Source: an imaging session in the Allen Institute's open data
# When a mouse stops running, the middle of its visual cortex changes twice

When this mouse stopped running, a large group of neurons in the middle depths of its visual cortex lost about half of their activity within a second, and the circuit's account of what was on the screen grew less exact. Then, typically 20 to 40 seconds into the pause, a second change began. A smaller group of neurons, subdued until then, started to produce large, slow bursts. In the longest rests, the circuit's account of a film grew worse again.

These late cells are the oddity of the session. Flashed pictures drive them hard, yet they say little about what is on the screen. Their signals also lengthen at rest, as though the same neurons had changed their way of firing.

## The circuit and the experiment

Primary visual cortex receives signals from the eye by way of the thalamus, whose axons end most densely in layer 4. Layer 5, just beneath, sends much of the cortex's output to the rest of the brain. This recording sampled excitatory neurons in six planes, 338 to 418 µm deep. That is probably layer 4 and the top of layer 5, although depth is the only guide.

The mouse, a female of about six and a half months in the Allen Institute's V1 Deep Dive project, had no task. For an hour she watched drifting gratings, scattered light and dark spots, photographs flashed three times a second, a 30-second film shown 30 times, and five minutes of plain grey. Her neurons made the calcium indicator GCaMP6s and were imaged six times a second. Many appeared in several planes, so 850 outlines came down to 483 cells. Activity below means firing inferred from calcium, scaled so that 1 is each cell's own average for the hour.

The ordinary visual properties were present. Responses to spots peaked about 0.2 seconds after onset, 23% of cells had a mappable receptive field, and 31% were tuned to full-screen gratings. A small grating patch fell beside most receptive fields and drew tuned responses from only 11%, so it says little about how these cells treat stimulus size.

The mouse's habits made the session useful. She ran for 35% of the time, at a median 34 cm/s, and between runs took rests lasting up to three minutes. Here "rest" means more than 20 seconds since she last ran, which covered another 36%. When she was still, her pupil was smaller and her lids narrowed. The eye tracker could measure the eye during 87% of running, about a third of short pauses and only 15% of rest. Rest was therefore a squinting and perhaps drowsy state.

## Running and rest favour different cells

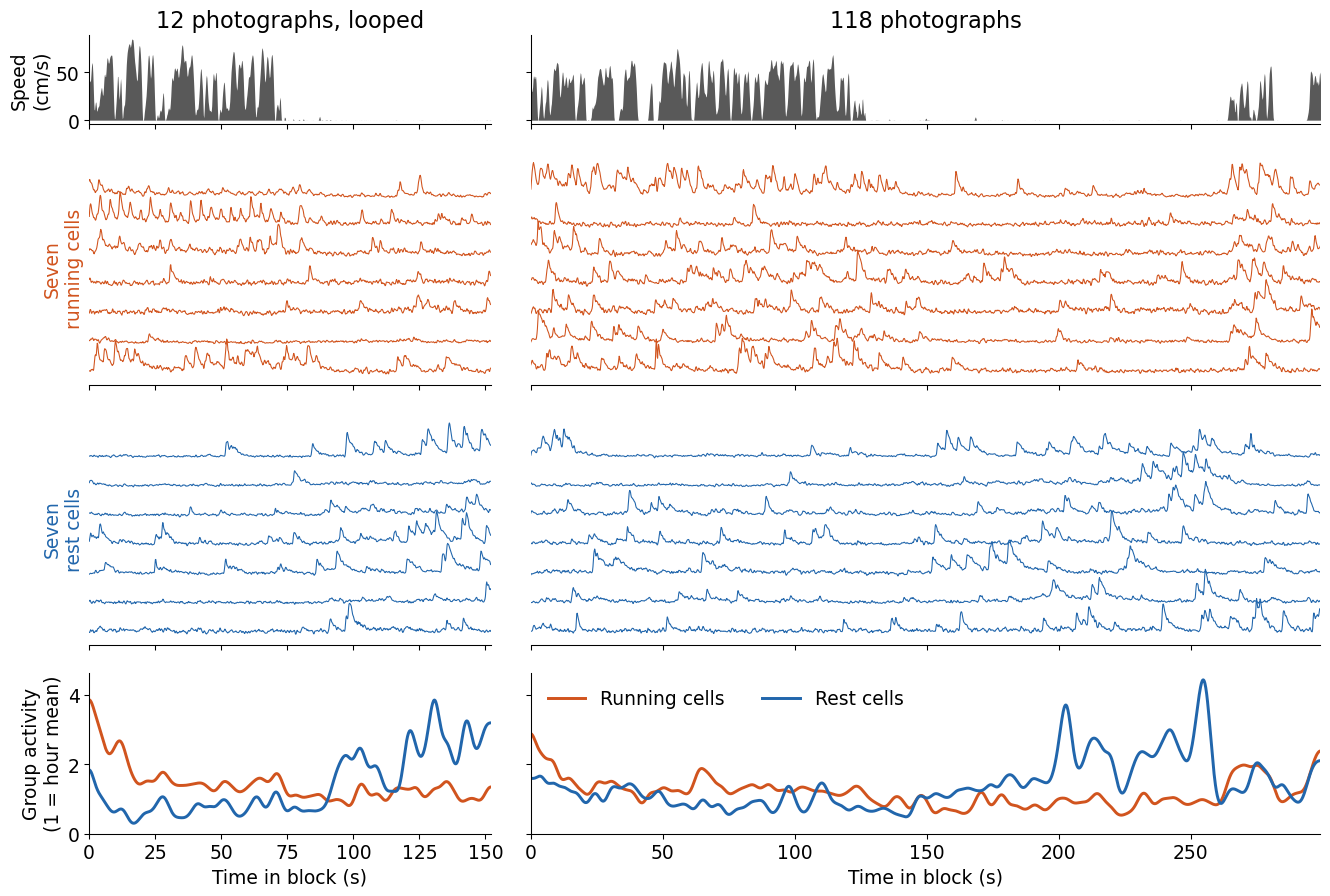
Of the 483 cells, 202 (42%) were reliably more active during running and 43 (9%) during rest. Chance would give about five of each. I will call them running cells and rest cells, though they are the two ends of a continuous range. With patterns across the whole screen, running cells averaged 1.57 during running and 0.87 at rest. Rest cells were almost the mirror image, at 0.84 and 1.58.

The figure shows the handover during the two blocks of photographs, using cells classified from the other stimuli alone. Of 22 rest cells identified that way, 21 preferred rest in the first block and 19 in the second. Running cells preferred running in 62% and 88% of cases, against 45% and 70% of all cells. The preference thus carries over between stimuli, most clearly in rest cells. A population average conceals it: during photographs, all cells together averaged 1.44 in running and 1.31 after 40 seconds of stillness.

For most running cells, running amplified vision and did little by itself. On the grey screen they averaged 0.68 while running and 0.62 at rest. Pakan and colleagues (2016) similarly found that excitatory cells largely ignore running in darkness.

Running cells became commoner with depth, making up 31% of the upper three planes and 59% of the lower three. Among the cells with the clearest signals the gap was smaller, 44% against 58%. Acetylcholine is a plausible cause. Yogesh and Keller (2024) showed that cholinergic axons in visual cortex signal locomotion, and that stimulating them enlarges responses in layer 5 without driving cells on their own.

Stray light from surrounding tissue does not explain the rest cells. During running, 41 of the 43 grew dimmer, while the tissue around nearly all of them grew brighter. The counts are uncertain, however. A stricter test leaves about 30 rest cells, whereas a harsher correction for stray light raises them to 111 and cuts running cells to about 150 or fewer.

## The two groups keep different time

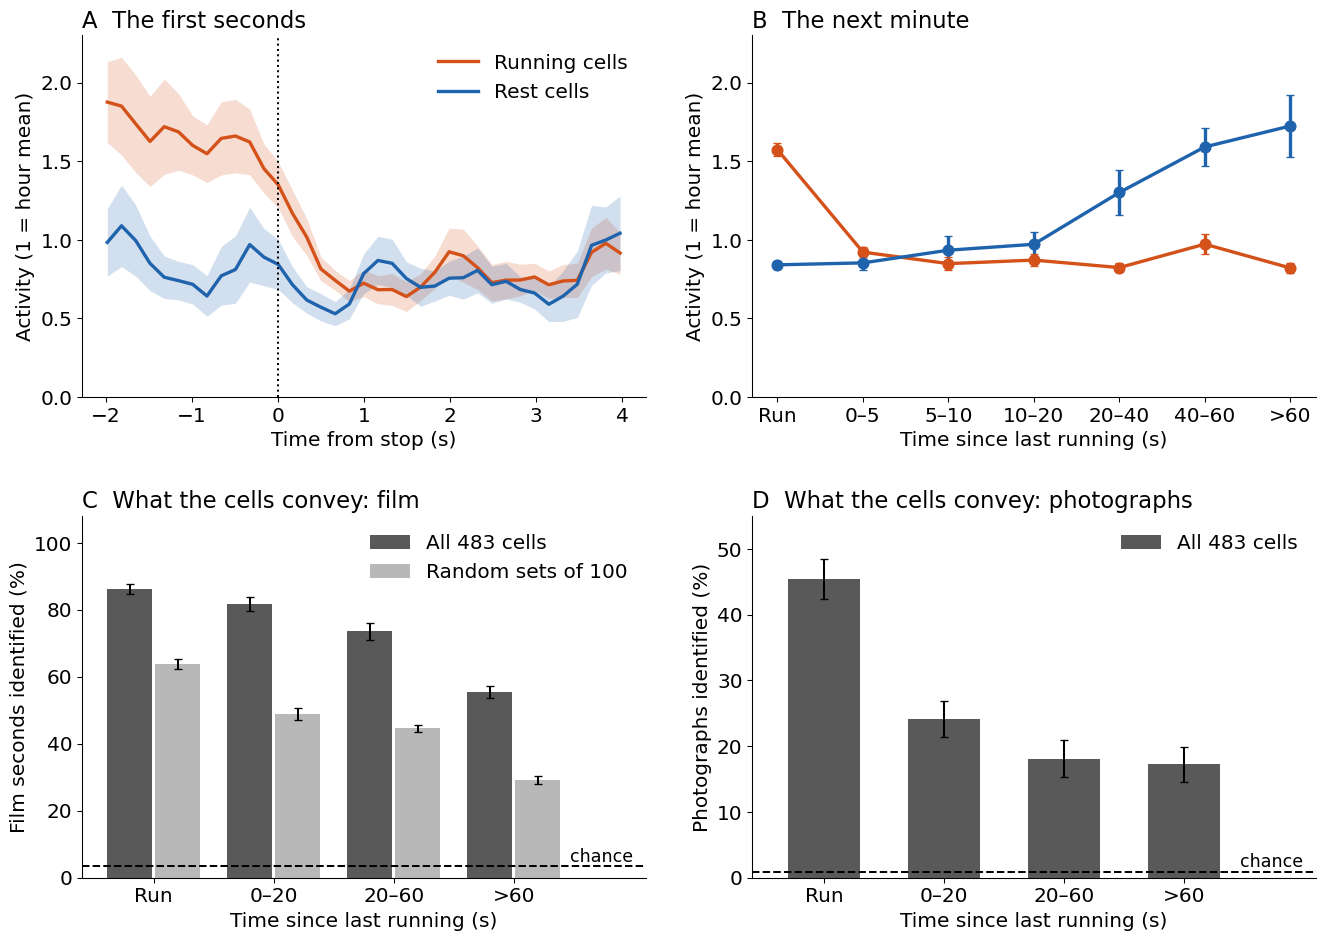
Running cells followed the legs closely (panel A). Across 22 clean stops, their activity fell from 1.69 in the last two seconds of running to 0.82 in the first two seconds of stillness. The fall was complete about half a second after the stop. They rose again at 28 of 29 clean starts.

Rest cells did not step into the gap (panel B). Through the first 20 seconds of stillness they stayed between 0.85 and 0.97, little different from running. They reached 1.30 between 20 and 40 seconds, and about 1.7 thereafter. Late activity exceeded early activity in nine of the ten pauses that lasted over a minute. The delay varied: the surge came about 20 seconds after the stop in one block of photographs and about 70 in the other. Movement of the brain under the microscope would end when the running did, so it is a poor explanation for this delay.

The eyelids could be responsible for part of the fast change, since they too narrowed at stops. They are unlikely to be the whole cause. During running, running cells stayed near 1.6 however wide the eye was. In short pauses they fell to 1.21 with the eye at its widest and 0.85 at its narrowest.

Two time courses suggest two controls. Reimer and colleagues (2016) found that when a mouse stops walking, the activity of noradrenaline axons in cortex falls quickly, while that of acetylcholine axons decays slowly with the pupil. Acetylcholine alone may therefore be too slow for so abrupt a fall. My guess is that a fast signal tied to movement sets the amplification of running cells, and that a slowly ebbing arousal signal holds rest cells down, perhaps through inhibitory neurons. Neither transmitter was measured here.

## Information falls at the stop, and again in long rests

During running, the pattern of activity across all cells identified which of the film's 30 seconds was playing 86% of the time, judged against other showings (panel C above). Chance is 3%.

In the first 20 seconds after a stop, running cells lost about 40% of their activity during the film, yet accuracy was still 82%. That steadiness came from numbers, since hundreds of cells carry more than enough signal for so easy a question. Random sets of 100 cells fell from 64% to 49% as soon as the mouse stopped, and the running cells alone from 84% to 67%.

Photographs, each seen for only a third of a second, exposed the loss even in the whole population (panel D above). The circuit picked the right one of 118 on 45% of presentations during running, 24% in the first 20 seconds of stillness, and 17 to 18% later. Most of the damage came with the fast change.

For the film there was a second decline. All cells together scored 74% between 20 and 60 seconds and 55% beyond a minute, and sets of 100 scored 45% and 29%, although running cells had little further activity to lose. Only two rests during the film lasted that long, but both showed it. Nor had the cells simply switched to an equally good code: resting showings compared only with each other gave about 60%.

Better coding during running is also known from a large survey of mouse visual cortex, where it was attributed to more reliable single cells (Christensen and Pillow, 2022). In the visual thalamus, inactive states bring weaker and burstier responses to films (Spacek and colleagues, 2022), and these layers would inherit that. The eye is a serious rival for both declines, because drooping lids and drifting gaze would also degrade the image. The mouse had not stopped seeing: at rest, cells still answered their preferred spot on the screen, at roughly half strength. But this recording cannot divide the loss between eye and brain.

## Rest cells are driven by the screen but barely describe it

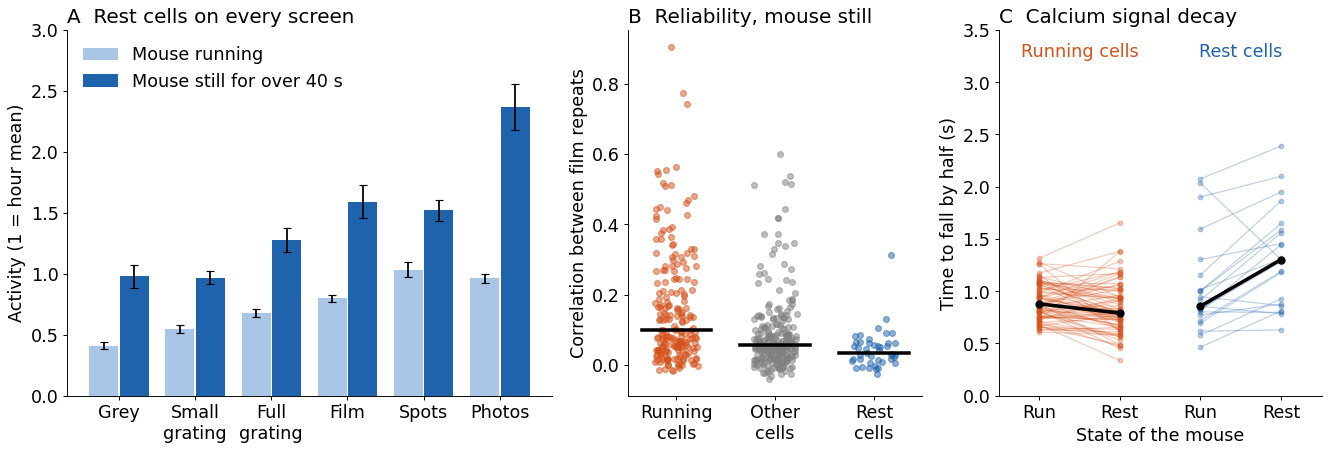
Rest cells rose at rest whatever was on the screen (panel A). Even on plain grey they went from 0.41 during running to 0.98 after 40 seconds of stillness, with 37 of the 43 increasing. Unlike running cells, then, they needed no stimulus to show their preference.

They did not ignore the outside world, however. In those long pauses they averaged 1.3 to 1.6 with full-screen gratings, spots or film, and 2.4 with flashed photographs, while the small grating added nothing. State and stimulus roughly multiplied: photographs more than doubled their activity over grey, whether the mouse ran or rested.

The screen could switch them within a single rest. When the first block of photographs ended, they fell from 3.2 to 0.8 during a 12-second gap, then returned to 2.9 for the film's first 15 seconds or so. The mouse did not run at any point in that sequence.

Yet their bursts seldom came at the same moment of the film (panel B). In showings with little or no running, only 26% of rest cells repeated their response reliably, against 63% of running cells and 45% of the others. The 43 rest cells identified the film's second 15% of the time at rest, whereas equally large sets of running cells managed 25 to 35%. Even in the state that favoured them, rest cells were the poorer witnesses. They were not blind: about a fifth had receptive fields, and at least as many were tuned to gratings. With the looped photographs at rest, few cells of either kind were reliable.

One possibility is that rapid flashes set off shared surges in a drowsy thalamus and cortex, and that rest cells burst on those surges regardless of which picture caused them. In support, the average correlation between well-separated cells doubled at rest during photographs, from 0.031 to 0.066. Against a general version of this idea, it did not rise at all during the film.

## The signals of rest cells lengthen at rest

Among cells with strong signals, a large calcium transient at rest took a median 1.30 seconds to fall by half in 23 rest cells, and 0.79 seconds in 79 running cells (panel C above). During running the two sets were alike, at 0.86 and 0.88 seconds. Nineteen of the 23 rest cells slowed when the mouse rested. Much of their slowness therefore belongs to the state, and probably reflects longer bouts of firing.

Under the microscope they were not a class apart. They stood out more brightly than running cells, 18% above their surroundings against 11%, but cells in neither group were about as bright as rest cells. They looked somewhat more often like filled discs, without a dark nucleus: 77% had a centre brighter than their rim, against 56% of running cells, a weak difference in so few cells. They were scattered across the field with no sign of a cluster.

Appearance matters because a heavy load of indicator buffers calcium and is thought to slow the signal, and a filled nucleus is a recognised sign of an unhealthy cell (Dana and colleagues, 2014). Brighter cells here did have slower signals. But a fixed load of indicator would not by itself produce a 20-second delay, or a decay that changes with behaviour. Slow decay also still went with a preference for rest after allowing for brightness. Excess indicator might nonetheless change how a neuron fires, or make it visible only when it bursts. The late activity is well supported. That it marks a natural cell type remains a guess.

## Responses fade whether or not the pictures repeat

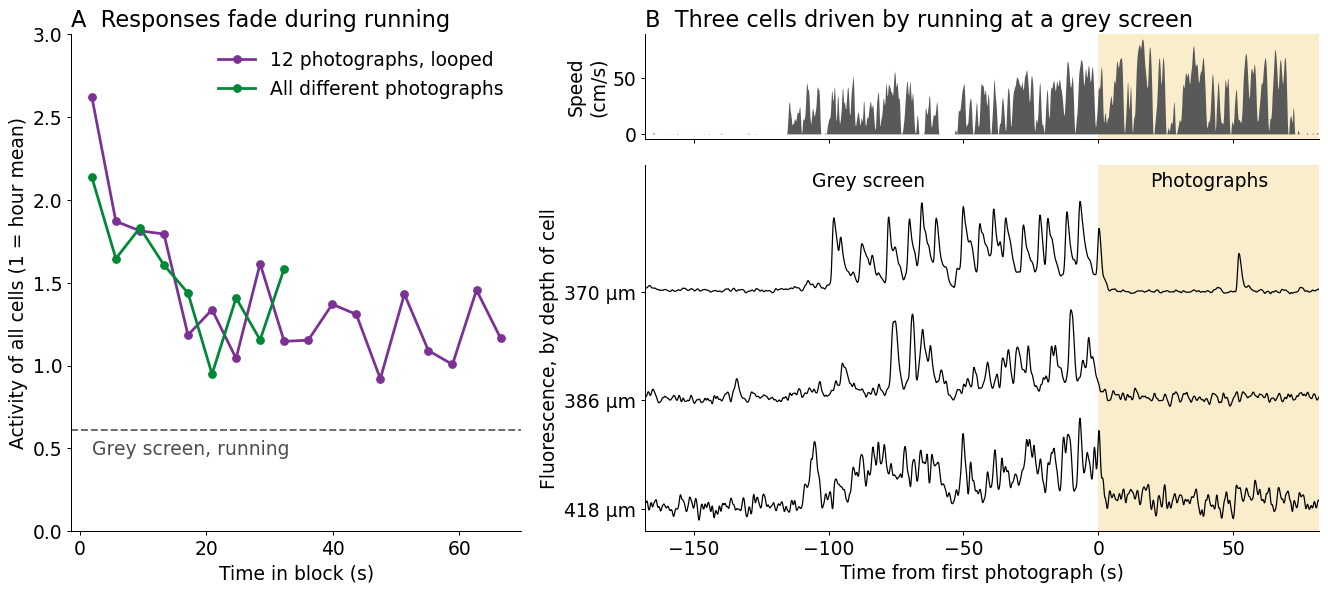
Both blocks of photographs happened to begin while the mouse was running, which allows a view of adaptation within one behavioural state (panel A). When twelve photographs were looped, the population began at 2.62 and settled near 1.27 after about 15 seconds. Of 157 cells that followed the loop reliably, 81% declined.

This looks like growing familiarity with the twelve pictures. However, the other block began with a string of photographs that were all different, and activity fell over the same period from 2.14 to almost the same level, 1.31. When its opening twelve pictures came round again 75 seconds later, they evoked only 1.00, so they were not unusually strong stimuli. Most of the fading therefore did not need repetition.

Other signs of memory for a particular stimulus were weak. The twelve looped photographs, already seen 40 times, later evoked 1.20 against 1.35 for the other 106, a difference within the variation between pictures. For tuned cells, a full-screen grating that followed a similar orientation one second earlier evoked 95% of the response that followed a dissimilar one, with a plausible range of 84 to 108%.

The fading did not even need a new stimulus. On 11 occasions when the mouse broke a rest by running in the middle of a block, activity began high and fell each time, on average from 2.3 to 1.4 within about half a minute. The circuit seems to answer any sudden rise in drive strongly and then settle. Depression of thalamic synapses or a slow build-up of inhibition could do this. So could a passing surge of arousal, and this session cannot separate them.

## A few cells signal running when there is little to see

While the mouse ran, 92% of cells were more active with photographs than with grey. Six were instead at least twice as active when running at a grey screen as when either resting before it or running with photographs. Erratic firing can pass that test by chance, but three cells, at different depths and positions, proved consistent (panel B above). Later, with only the small grating patch on the screen, they ranked in the top 1% of cells during running and were about three times as active as in pauses.

The most extreme, 370 µm deep, was about 50 times more active in running than at rest on the grey screen. When photographs began it fell almost silent within a few seconds, although the mouse kept running. Its activity during running with photographs was one twenty-third of that with grey. During full-screen gratings it fired in the one-second grey gaps, at six to eight times its level during the gratings. Sparse spots, which leave most of the screen grey, left it highly active.

These cells were not simple speedometers. In the long run on grey, the three took 7 to 18 seconds to reach half of their eventual level. They resemble VIP interneurons, which are active in running and suppressed by strong contrast (Millman and colleagues, 2020), although the indicator here was targeted to excitatory cells. They may combine a drive related to arousal with unusually strong inhibition from widespread contrast.

## What this circuit appears to do

In this one mouse, the middle layers of visual cortex passed through three conditions. During running, visual responses were large and informative. In a brief pause they were much smaller and less informative, though the population still followed a film well. In prolonged rest the film was conveyed less faithfully again, and a minority of cells produced long bursts that grew with stimulation but said little about its content. Treating all stillness as one state would have merged the last two. Whether the late cells exist in an unperturbed cortex could be settled by electrical recordings in mice without indicator, with the eyelids watched throughout.

